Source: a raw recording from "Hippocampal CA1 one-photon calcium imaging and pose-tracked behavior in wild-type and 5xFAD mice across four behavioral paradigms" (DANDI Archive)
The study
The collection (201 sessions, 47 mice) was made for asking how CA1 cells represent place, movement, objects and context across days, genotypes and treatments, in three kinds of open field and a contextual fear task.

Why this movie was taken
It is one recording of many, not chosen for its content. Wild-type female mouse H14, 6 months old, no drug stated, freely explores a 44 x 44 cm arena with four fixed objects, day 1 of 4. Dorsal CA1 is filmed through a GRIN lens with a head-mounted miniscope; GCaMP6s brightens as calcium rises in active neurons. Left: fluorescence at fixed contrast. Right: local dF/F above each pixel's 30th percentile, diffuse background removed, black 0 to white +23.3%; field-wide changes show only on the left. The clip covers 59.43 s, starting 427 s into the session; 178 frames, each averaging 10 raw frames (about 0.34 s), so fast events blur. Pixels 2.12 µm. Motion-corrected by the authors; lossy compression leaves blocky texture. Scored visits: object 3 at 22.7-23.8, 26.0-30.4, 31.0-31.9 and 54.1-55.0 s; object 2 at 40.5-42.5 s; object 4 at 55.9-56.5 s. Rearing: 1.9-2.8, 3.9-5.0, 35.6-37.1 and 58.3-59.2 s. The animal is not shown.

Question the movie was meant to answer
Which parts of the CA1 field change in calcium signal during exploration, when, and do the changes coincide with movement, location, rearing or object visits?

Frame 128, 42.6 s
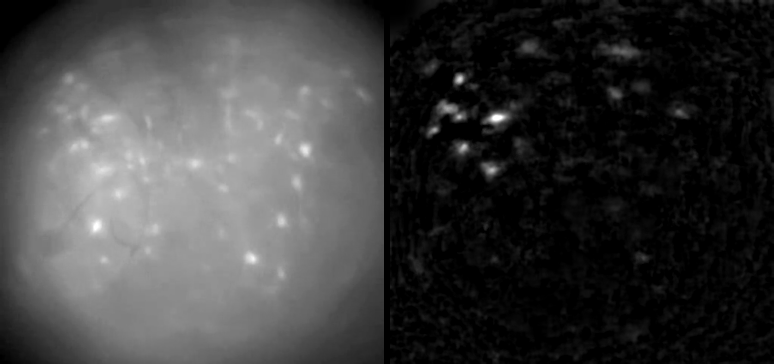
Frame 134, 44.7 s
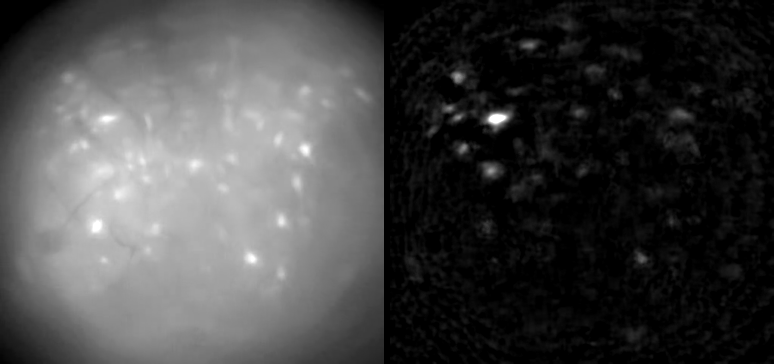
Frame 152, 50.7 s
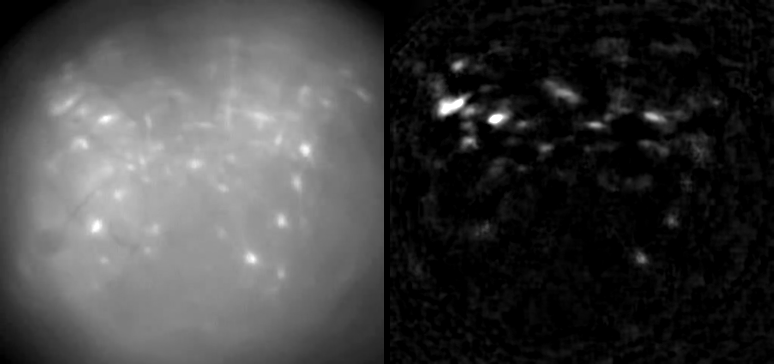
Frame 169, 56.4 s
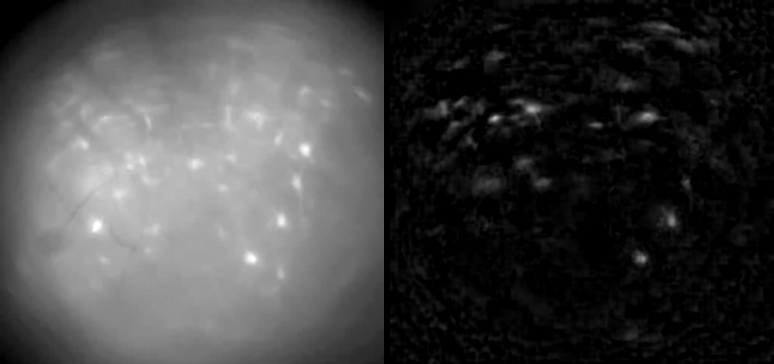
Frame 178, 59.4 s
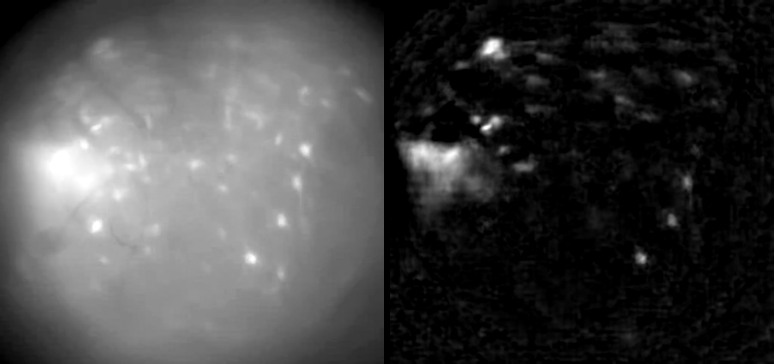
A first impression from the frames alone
Explosive calcium-like rise about 200 µm wide in the last second. Frames: a region far larger than one in-focus soma goes from faint (58.4 s) to massively bright in both raw and dF/F (59.4 s). Its area jumps more than fourfold in about a third of a second, and it is still growing when the clip ends. It overlaps a rear (58.3-59.2 s) and arrival at the wall (58.1 s), but earlier rears produced nothing of this size. Established: virus-related calcium waves of similar width are reported in CA1 but advance at only 5-25 µm/s (PMC11265795), which does not fit brightening almost in place. Inference: synchronous population firing with neuropil, a bright out-of-focus source, the start of an abnormal event in a wild-type animal, or a light or mechanical artefact as the implant nears the wall during rearing.

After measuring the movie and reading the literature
Sudden wide calcium flare at CA1 field edge
In the last second of this recording, one hazy patch of mouse hippocampus about 150 µm wide brightened by about half almost in place, far more light than any single cell measured gave; its cause is untested, because the clip ends while it is still rising.

What is seen. In the final second of this recording a hazy patch at the left edge of the CA1 field brightens by at least 45% (64% relative to the rest of the field, which dims 8.8%). It is one event, in 1 of 6 movies. Nothing else at that site exceeds about 10% in the preceding 58 s.

The first reader's growth claim needs correcting. Area above a fixed threshold jumps 4.6-fold, but half-maximum area grows only 7%, about 150 to 155 µm across. The patch mainly brightens in place, with uneven gain and a modest inward shift of its peak. The last frame is partly clipped.

Could processing have made it? The square edges in the right panel come from background subtraction and compression, but the patch is in the left panel too. Averaging ten raw frames blurs timing, so the true rise may be faster or stepped; it cannot create a local patch in two successive frames. Motion correction might warp tissue (up to 0.8 px nearby) but not add this light. Excerpting matters most: the clip ends mid-rise, so outcome and duration are unknown.

What it is not, probably. One blurred cell is unlikely: the patch gives at least 72 times the extra light of any of eight in-focus cells or clusters. A tilt is unlikely: in eleven earlier dimming episodes the patch ratio rose at most 9%. Rearing alone does not explain it: 1 of 4 rears here and 0 of 13 elsewhere.

What it may be. In 1 of 5 other movies, mouse H33, two diffuse patches of 156 and 201 µm drift at 13.9 and 8.0 µm/s. These speeds fit virus-indicator waves in CA1 (PMC11265795: 5-25 µm/s, 200-300 µm, synapsin promoter). So slow waves seem to exist in this collection. But H33 is another mouse, its second onset is about eight times slower (two-frame gain 0.070 against 0.544), and H14 shows no front, plateau or decay. Day 3 of H14 shows nothing at the site, though she was almost still.

My judgement (inference): start of such a wave 40%, brief synchronous burst 40%, artefact 10%, one defocused cell 7%, file fault 3%. Cause, abnormality and link to the virus are untested.

The record text delivered does not mention such events and no paper was found. The seconds after frame 14483 of the authors' existing video would decide: slow drift and plateau mean a wave; decay in place means a burst or one cell; abrupt disappearance means an artefact.

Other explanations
1. Brief synchronous burst without a wave, interictal-like or physiological. About 40%. For: fast in-place rise; the rear (58.3 s) and wall arrival (58.1 s) fall in the same second; small rises at this site of +8.6% (3.7 s, between two rears) and +10.4% (36.6 s, in a rear). Against: a similar rise (+8%) at 28.9 s had no rear; only 1 of 4 rears here and 0 of 13 elsewhere had a large rise. No offset seen.
2. Optical, light or mechanical artefact. About 10%. For: rear at the wall; the rest dims 8.8% as the patch brightens, as a tilt might do; up to 0.8 px local shift; dark-vessel contrast rises less than the light (1.06 against 1.15), so much of the light is haze. Against: in 11 earlier dimming episodes of 5-11% the patch ratio rose at most 9%; patch is local and graded. The vessel test does not discriminate, because defocused tissue also looks like haze.
3. One strongly defocused cell. About 7%. For: nearly fixed outline (half-maximum area +7%), as a blurred point would have. Against: at least 72x the light of any of 8 in-focus sources; uneven gain and shifting peak.
4. Codec, splice or display fault. About 3%. The square edges on the right panel come from background subtraction and blocks, but the patch is in the left panel over two or more frames.

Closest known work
Nearest: PMC11265795 (opened in passages), aberrant hippocampal Ca2+ microwaves after synapsin-driven AAV indicators; 200-300 µm wide, 5-25 µm/s, plateau-like, two-photon. Same: CA1, AAV GCaMP6s, similar titre, roughly similar width. Differs: H14 is 150-155 µm, rises in under a second nearly in place, CAG promoter, one-photon, no propagation seen. The authors say other promoters are not excluded. Left as possibly new: a sub-second in-place onset, and (in H33) slow waves with CAG and one-photon imaging; neither proved virus-related here.
PMC4770289 (opened in passages): kainate-treated freely moving mice, CA1 microendoscope, whole-field flashes then a spreading wave (mean +218%, half-width 31 s). Same: one-photon CA1, fast flashes. Differs: convulsant, whole field.
PMC5604087 (opened in passages): brief large epileptiform events in GCaMP6 transgenic cortex, more than 1 mm across. Differs: region, transgenic, size.
PMC10998915 (opened in passages): AAV GCaMP6s in dentate gyrus causes seizures by EEG. Differs: region, no imaged patch in the passages read.
PMC5784157 (abstract only): slow moving source in the epileptic hippocampus in vitro.

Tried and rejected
- Growth speed from fixed-threshold area: amplitude-driven; half-maximum area used instead.
- Ratio alone as the size of rise: inflated by the 8.8% dimming of the rest; absolute rise is +45%.
- Frame shift: right half 0.16 px or less, local up to 0.8 px.
- Tilt or field dimming: 11 earlier dimming episodes, patch ratio at most +9%.
- Vessel-shadow test for depth of the light: inconclusive.
- Rearing as the trigger: 1 of 4 rears here, 0 of 13 in other movies.
- Same site on day 3: at most +7.9%, but the animal was almost still.
- H23 candidates: clusters of sharp cells, not a diffuse patch.

